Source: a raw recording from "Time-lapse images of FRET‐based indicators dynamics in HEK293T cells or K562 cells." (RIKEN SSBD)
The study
Clustered protocadherins are cell-surface adhesion proteins involved in neuronal self-recognition. Two separately transfected populations of live HEK293T cells were mixed and imaged 24 h later by confocal microscopy (60x, one plane). One expresses mouse protocadherin γB2 with the donor mTurquoise2 in extracellular domain EC1, the other γB2 with the acceptor Venus in EC5. Both lack the intracellular domain and have optimized linkers.

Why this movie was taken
It is one of a collection comparing original with optimized linkers and matched with mismatched protocadherin pairs; this is a matched pair. Both panels show the same 27.6 x 7.2 µm field at one donor-acceptor cell contact: top, cyan, donor (405 nm excitation); bottom, yellow, acceptor excited directly at 515 nm, not a FRET channel. There are 60 frames about 1.04 s apart, 0 to 61.3 s. Between frames 10 (9.4 s) and 11 (10.5 s), a brief full-power 515 nm pulse was aimed at an undrawn circle 2.8 µm wide, about 86% from the left and 40% from the top of each panel, to bleach Venus. In this assay, donor brightening there would indicate FRET. Images are lightly smoothed and enlarged 3x (0.046 µm per pixel), with separate fixed contrast per channel and no drift or fading correction.

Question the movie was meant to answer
Does the donor signal at the targeted spot change after the acceptor-bleaching pulse, and how do both channels behave there and along the rest of the contact?

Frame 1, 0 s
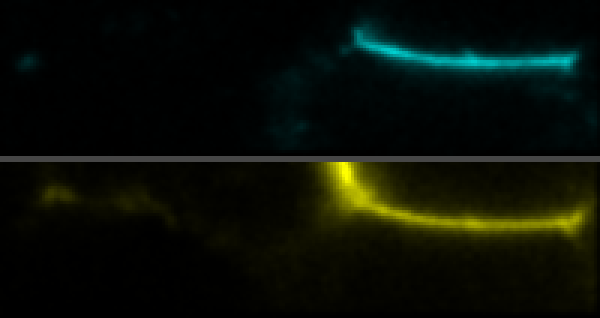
The two cells are holding matched γB2 protocadherins together at a shared contact. In other work, clustered protocadherins bind in trans as antiparallel partners, with EC1 of one molecule meeting EC4 of the other, while cis dimers formed through membrane-proximal domains help link these pairs into zipper-like arrays. That geometry should bring mTurquoise2 on EC1 close to Venus on the opposing EC5, so bound donors would lose some energy to Venus by FRET. Without the intracellular domain, adhesion rests on the extracellular and membrane parts.

Before the pulse, the donor is concentrated in a thin, continuous line along the contact, and only faint donor membrane leads away below each end, so the donor cell probably lies beneath and the acceptor cell above. Venus follows the same line, as expected if homophilic binding traps both proteins there. Past the left end, where the donor stops, Venus continues brightly upward, probably as acceptor-cell membrane or a contact between two acceptor cells.

Overlap shows shared location, not nanometre proximity. Bleaching Venus near the contact's right end will test that: donors released from FRET should brighten there, and any Venus recovery would report how freely the adhered molecules exchange.

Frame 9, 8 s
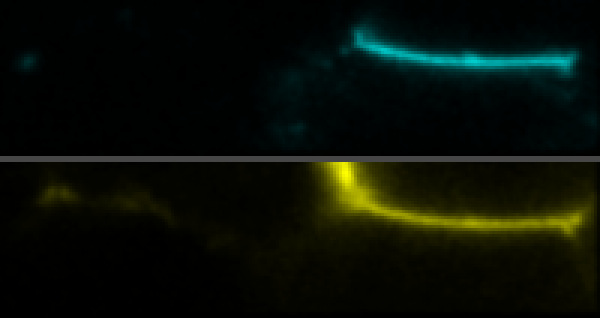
The contact holds steady through these last seconds before the pulse: the γB2 proteins of both cells stay concentrated along the same thin line, with the same ends and no gap, spread or new cluster. A small dense spot midway along the contact also keeps its place, and the tip near the bleach target changes shape only slightly, probably through small membrane movements.

This steadiness suggests that adhesion is at or near balance, with binding and unbinding roughly matched. It does not show that the molecules are locked in place, because labelled proteins swapping with identical ones would leave the line unchanged.

Venus along the contact is about 6% dimmer than at the start, most likely from bleaching by routine imaging rather than loss of protein. The donor does not fade with it. At the target mTurquoise2 drifts up by only a few percent, no more than its scatter allows, which slow acceptor loss could produce under FRET. A large, sudden local brightening after the pulse would stand out against this baseline.

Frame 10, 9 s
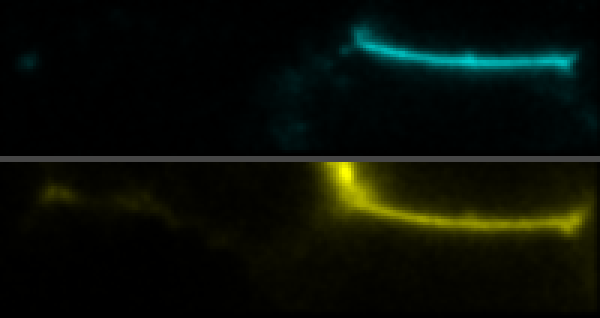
The γB2 contact does not visibly change in this last frame before the pulse. Donor and acceptor proteins keep the same line and ends, and the slight reshaping at the tip near the target is no more than frame-to-frame flicker. Adhesion therefore still looks balanced, and the donor cell shows no brightening beyond scatter where Venus is about to be bleached.

The small spot midway along the contact also persists. It is about 30% brighter than the neighbouring line in the donor and about 15% brighter in Venus, so it is more likely a place where both cells' proteins or membranes are denser, perhaps a small fold or a tighter patch of adhesion.

Venus is still intact at the target, so any FRET between bound partners should still be holding the donor below its full brightness. The next frame can test this: Venus loss with donor gain confined to the target would support close pairing, whereas a donor change along the whole contact would point to movement or focus.

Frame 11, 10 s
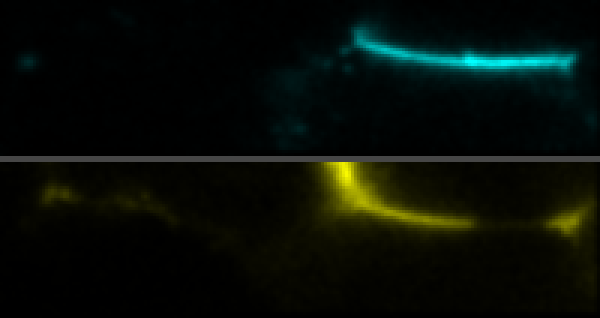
The γB2 proteins of the two cells now show evidence of close trans pairing: when the pulse destroys nearly nine tenths of the Venus along a short stretch of contact, mTurquoise2 brightens by about 45% along that same stretch. The donor line stays continuous, so the Venus gap means bleached fluorophore rather than lost adhesion. Donors there probably no longer pass energy to Venus on partners across the contact; the rise corresponds to an apparent FRET efficiency of about 30%. Since donor and acceptor were made in separate cells, this fits trans binding.

The gain is local and graded. Beside the gap's left edge, where Venus loses roughly a fifth to a third, the donor gains only 5 to 9%, and farther left both barely change. The contact's right tip keeps about four fifths of its Venus without a clear donor rise. This argues against a general focus or movement effect. Conversion of YFP to a CFP-like product, or activation of cyan proteins by yellow-exciting light, can mimic FRET in other work (PMC3072413). Three mismatched contacts in this dataset, however, lost as much Venus with donor changes of only about 0 to 5%, so such artefacts are probably minor.

The gap is still nearly dark with fairly sharp edges, so unbleached γB2 has not quickly refilled it. The small dense spot lies at its left edge and also brightens.

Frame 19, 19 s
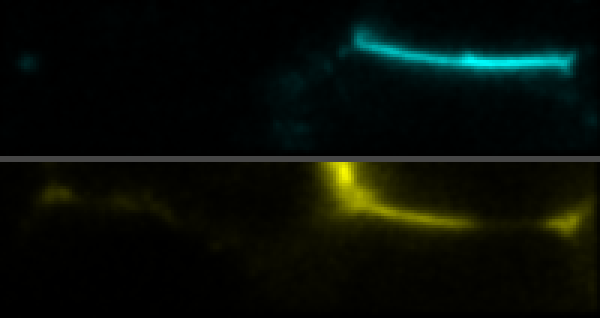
The acceptors in the γB2 contact are exchanging very little with their neighbours. About nine seconds after the pulse, the Venus gap is still nearly dark, with its centre at about a tenth of the earlier Venus level and its edges within about 0.1 µm of where they formed. Freely diffusing membrane proteins in other cells commonly move a micrometre or more in this time, enough to start filling a gap this size. Trans binding reinforced by cis links could be holding the acceptors: in other HEK293 cells, a related protocadherin lacking its intracellular domain forms ordered zigzag arrays at contacts (PMC11830823). The movie does not identify the restraint, however. Mismatched contacts in this dataset also refill little, so pairing with the donor cell need not be the cause. Local swapping between partners inside the gap would not show.

mTurquoise2 stays brighter along that same stretch, with a persistent step at the dense spot, as expected if these donors still face bleached partners and few intact acceptors have arrived to quench them. A stable photoproduct could also persist, so persistence alone does not settle that alternative. Venus fades slightly along the unbleached contact, probably from routine imaging rather than flow into the gap.

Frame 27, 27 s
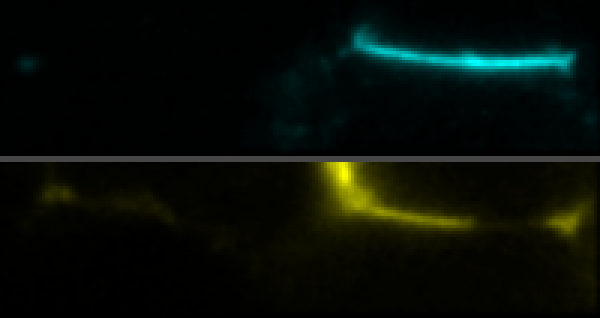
The bleached acceptors stay in place: about 17 seconds after the pulse, the Venus gap remains nearly dark, and neither the left part of the contact nor the unbleached tip has visibly spread into it. Acceptors are also not arriving in detectable numbers from the rest of the acceptor cell's membrane, so slow exchange now looks more likely than a brief delay. A small pool of unbound γB2 available to replace bound molecules could contribute too.

mTurquoise2 stays raised beside the gap, with only slight changes at the dense spot that are within flicker. This step does not show that donors are immobile. Under FRET, a donor entering the bleached stretch would brighten and one leaving would be quenched again, so the step mainly marks where intact Venus is missing. A photoproduct carried by immobile acceptors would leave the same pattern.

At the unbleached tip the donor has begun to brighten slowly, by several percent, with a small bulge forming on the acceptor-cell side. A rise this gradual, well after the pulse, probably reflects reshaping of the membrane there rather than a sudden loss of FRET.

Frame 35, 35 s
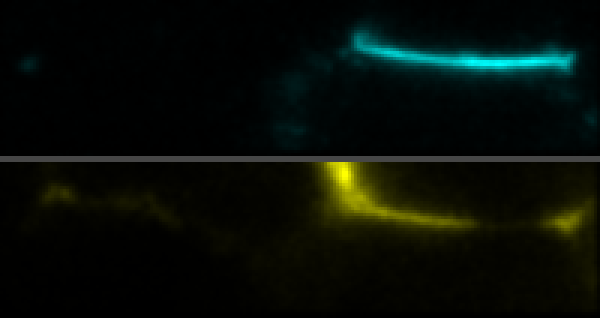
The γB2 contact keeps its bleached stretch, so the acceptors are still exchanging too slowly to refill it about 25 seconds after the pulse. A faint Venus thread crosses the gap, but it was already there right after the pulse, at about a tenth of the earlier Venus level, and has not strengthened since. It is therefore mostly Venus that survived the pulse. The edge beside the unbleached tip lies about 0.1 µm farther into the gap, too small a shift to count as recovery.

mTurquoise2 stays raised along the same stretch, and the donor line remains continuous. Adhesion has therefore outlasted the bleach with no visible loosening, and the donors are not being detectably quenched again, as expected while intact Venus stays scarce there. At the gap's left edge the dense spot is beginning to fade, while the donor-rich bulge by the tip persists and is slightly stronger, so the membrane is probably reshaping slightly along the contact.

Venus in the unbleached contact and tip is fading slightly, probably from continued imaging, but allowing for that still leaves no recovery at the gap's centre. Slow exchange is therefore supported, but complete immobility is not shown.

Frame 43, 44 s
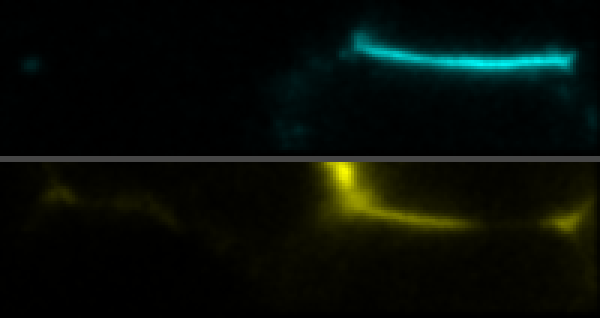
The bleached acceptors still have not mixed with intact ones: about 34 s after the pulse, the Venus gap is nearly dark and keeps its width of about 3.7 µm at half depth. Its faint thread has not strengthened, so it looks like residual or out-of-focus Venus rather than a growing stream of arrivals. Mixing of 0.01 µm²/s along the contact would have lifted the centre by about half and visibly blurred the edges. Neither has happened, so effective mixing is probably a few thousandths of a µm²/s or less, far slower than many free membrane proteins in other cells. Rebinding within an adhesive array could cause this, but so could crowding or a small free pool.

mTurquoise2 remains raised across the gap, without the drop expected if many intact acceptors had returned to quench it. The dense spot at the gap's left edge is losing its donor excess steadily, a lasting change rather than flicker. Venus there falls too, so loss of local membrane or protein explains it better than renewed quenching.

At about 38 s a small donor-labelled punctum appears inside the donor cell just below the contact near the tip. It touches the contact about a second later and is gone by about 44 s. It may be a vesicle delivering or collecting γB2.

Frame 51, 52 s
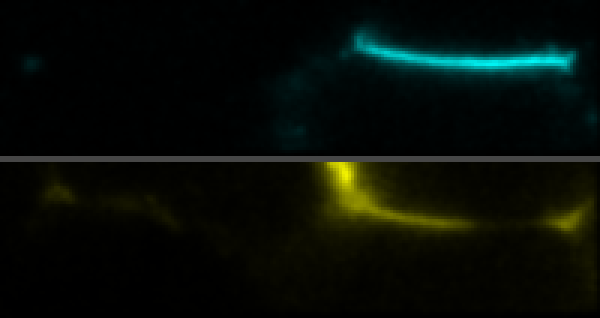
The acceptor cell has still not refilled the bleached stretch of the γB2 contact with intact Venus about 42 s after the pulse. The faint thread across the gap is no stronger than flicker allows, and the Venus beside it keeps nearly the same boundaries. Most acceptors therefore remain where they were, although a small exchanging fraction at the edges could go unseen.

mTurquoise2 remains bright along a continuous line through the bleached stretch, so the donors show no detectable return to quenching and the cells stay attached. The dense spot has now sunk to the level of the neighbouring gap in the donor, so the donor rise looks more graded than stepped. Its loss has been steady for some 20 s, and Venus at the spot has fallen faster than along the rest of the contact. A fold that flattens, or a tight patch that disperses, fits this better than mixing, because incoming Venus would have quenched the donor while raising Venus.

The donor beside the unbleached tip remains brighter than it was just after the pulse, while Venus there, allowing for fading, has changed little. This may be donor membrane gathering or reshaping there, and partial release from FRET as Venus fades could add to it.

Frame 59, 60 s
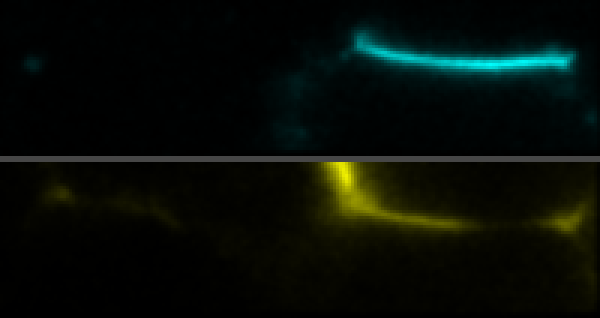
The γB2 contact nears the end of the recording still joined: about 50 s after the pulse, the cells share a continuous donor line, and the acceptor cell still has not refilled the bleached stretch with intact Venus. Both edges of the gap have crept about 0.1 to 0.3 µm in the same direction, so the membrane has probably shifted slightly rather than mixed, and the gap's centre shows no gain. Most acceptors therefore probably stay close to where they were bleached. Trans binding, cis links, crowding or a small free pool could each restrain them, and the movie cannot separate these.

mTurquoise2 remains about 40% above its earlier level through the gap, with its highest part now toward the tip. Persistent donor gain where Venus is missing is what released FRET predicts when few intact acceptors return, so this matched pair probably holds its EC1 and EC5 labels within nanometres across the contact. A stable Venus photoproduct could also persist, but mismatched contacts in this dataset show almost no such donor gain after the same loss of Venus. Acceptor-only cells given the same pulse would test it directly.

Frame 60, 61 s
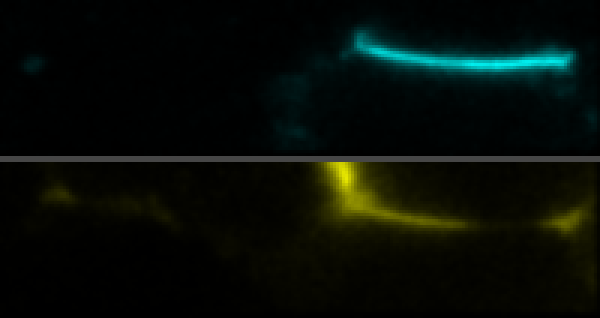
The γB2 contact does not visibly change in this last second. The donor line stays continuous, and Venus is still largely missing from the bleached stretch about 51 s after the pulse. The slight shift of the gap's edge beside the unbleached tip does not advance, so it is not evidence of exchange.

Over the whole movie, mTurquoise2 rose where Venus was destroyed and stayed raised, while the unbleached contact showed no matching jump and its Venus slowly faded. The donor near the unbleached tip rose too, but gradually over tens of seconds, while the dense spot at the other edge of the gap faded away, so small membrane changes ran alongside the bleaching response. Released FRET between trans-bound partners explains the sudden jump best.

The persistent gap shows slow refilling but cannot separate trans binding, cis links, crowding or a small free pool. The pulse probably also bleached Venus above and below this plane, reducing the nearby supply.

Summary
Two HEK293T cells hold γB2 protocadherins together at a shared contact. In other work, clustered protocadherins pair across cells as antiparallel EC1–EC4 partners, and cis dimers link these pairs into zipper-like arrays (PMC8901172); here, that geometry should place donor EC1 near acceptor EC5. From 0 to 9 s both proteins stay concentrated along one thin line while the donor cell's free membrane is faint, as expected for adhesive trapping near balance. Venus fades by about 6%; the donor does not.

By 10 s the pulse has destroyed nearly nine tenths of the Venus over a stretch about 3.7 µm wide at half depth, and mTurquoise2 has brightened by about 45% there while its line stays continuous. The contact therefore survives; the donors have probably lost their energy acceptors. From 19 to 61 s the gap's centre stays at about a tenth of its earlier Venus, even allowing for fading, and the donor stays raised, so few intact acceptors return. Neighbouring Venus fades by about a quarter, probably from imaging. Mixing along the contact is no more than a few thousandths of a µm²/s. An adhesive array could restrain acceptors, but bleached Venus also refilled little in three mismatched contacts of this dataset, so pairing with the donor cell is not shown to be the cause; crowding, a small free pool or out-of-plane bleaching could contribute.

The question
Yes: the donor brightens at the target when Venus is bleached, as seen between the 9 s and 10 s frames, and it stays about 40 to 50% above its earlier level at 27, 52 and 61 s. Venus drops to a faint thread there without recovery. The unbleached tip keeps about four fifths of its Venus without a donor jump, and the left contact changes much less, in step with its smaller Venus loss, which argues against a focus or movement effect. Elsewhere, Venus fades gradually. The tip's donor rises only slowly, mostly after 15 s.

The movie answers the question of donor change clearly, and released FRET fits best, with an apparent efficiency of about 30%. Another matched γB2 contact also brightened, by about 28%, whereas three mismatched contacts that lost as much Venus changed by only about 0 to 5%. That makes a Venus photoproduct, or activation of the donor by the pulse, an unlikely main cause, though acceptor-only cells were not examined. Efficiency from one contact cannot compare linkers.

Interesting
1. The gap's edges creep about 0.1 to 0.3 µm in the same direction by 61 s, while its centre does not recover. The membrane probably shifted slightly rather than γB2 exchanging at the array's edge. Moderate confidence, because the shift is close to the optical limit. Fading-corrected FRAP of trans- and cis-interface mutants, with isolated acceptor cells as a control, would show what slows exchange.

2. A small dense spot midway along the contact fades steadily from about 29 s and has merged with the gap by about 50 s, in donor and Venus alike, while a donor-rich bulge grows near the tip from about 15 s. Folds or tight adhesive patches may relax at one place and form at another. Moderate confidence in the changes, low in their cause. Z-stacks with a membrane dye in unbleached contacts would help.

3. Venus continues brightly upward where the donor line ends. The acceptor cell may touch another acceptor cell there, which would form a γB2 contact without donor. Moderate confidence that the contact partner changes, low about its identity. Cell-specific cytoplasmic markers would show it.

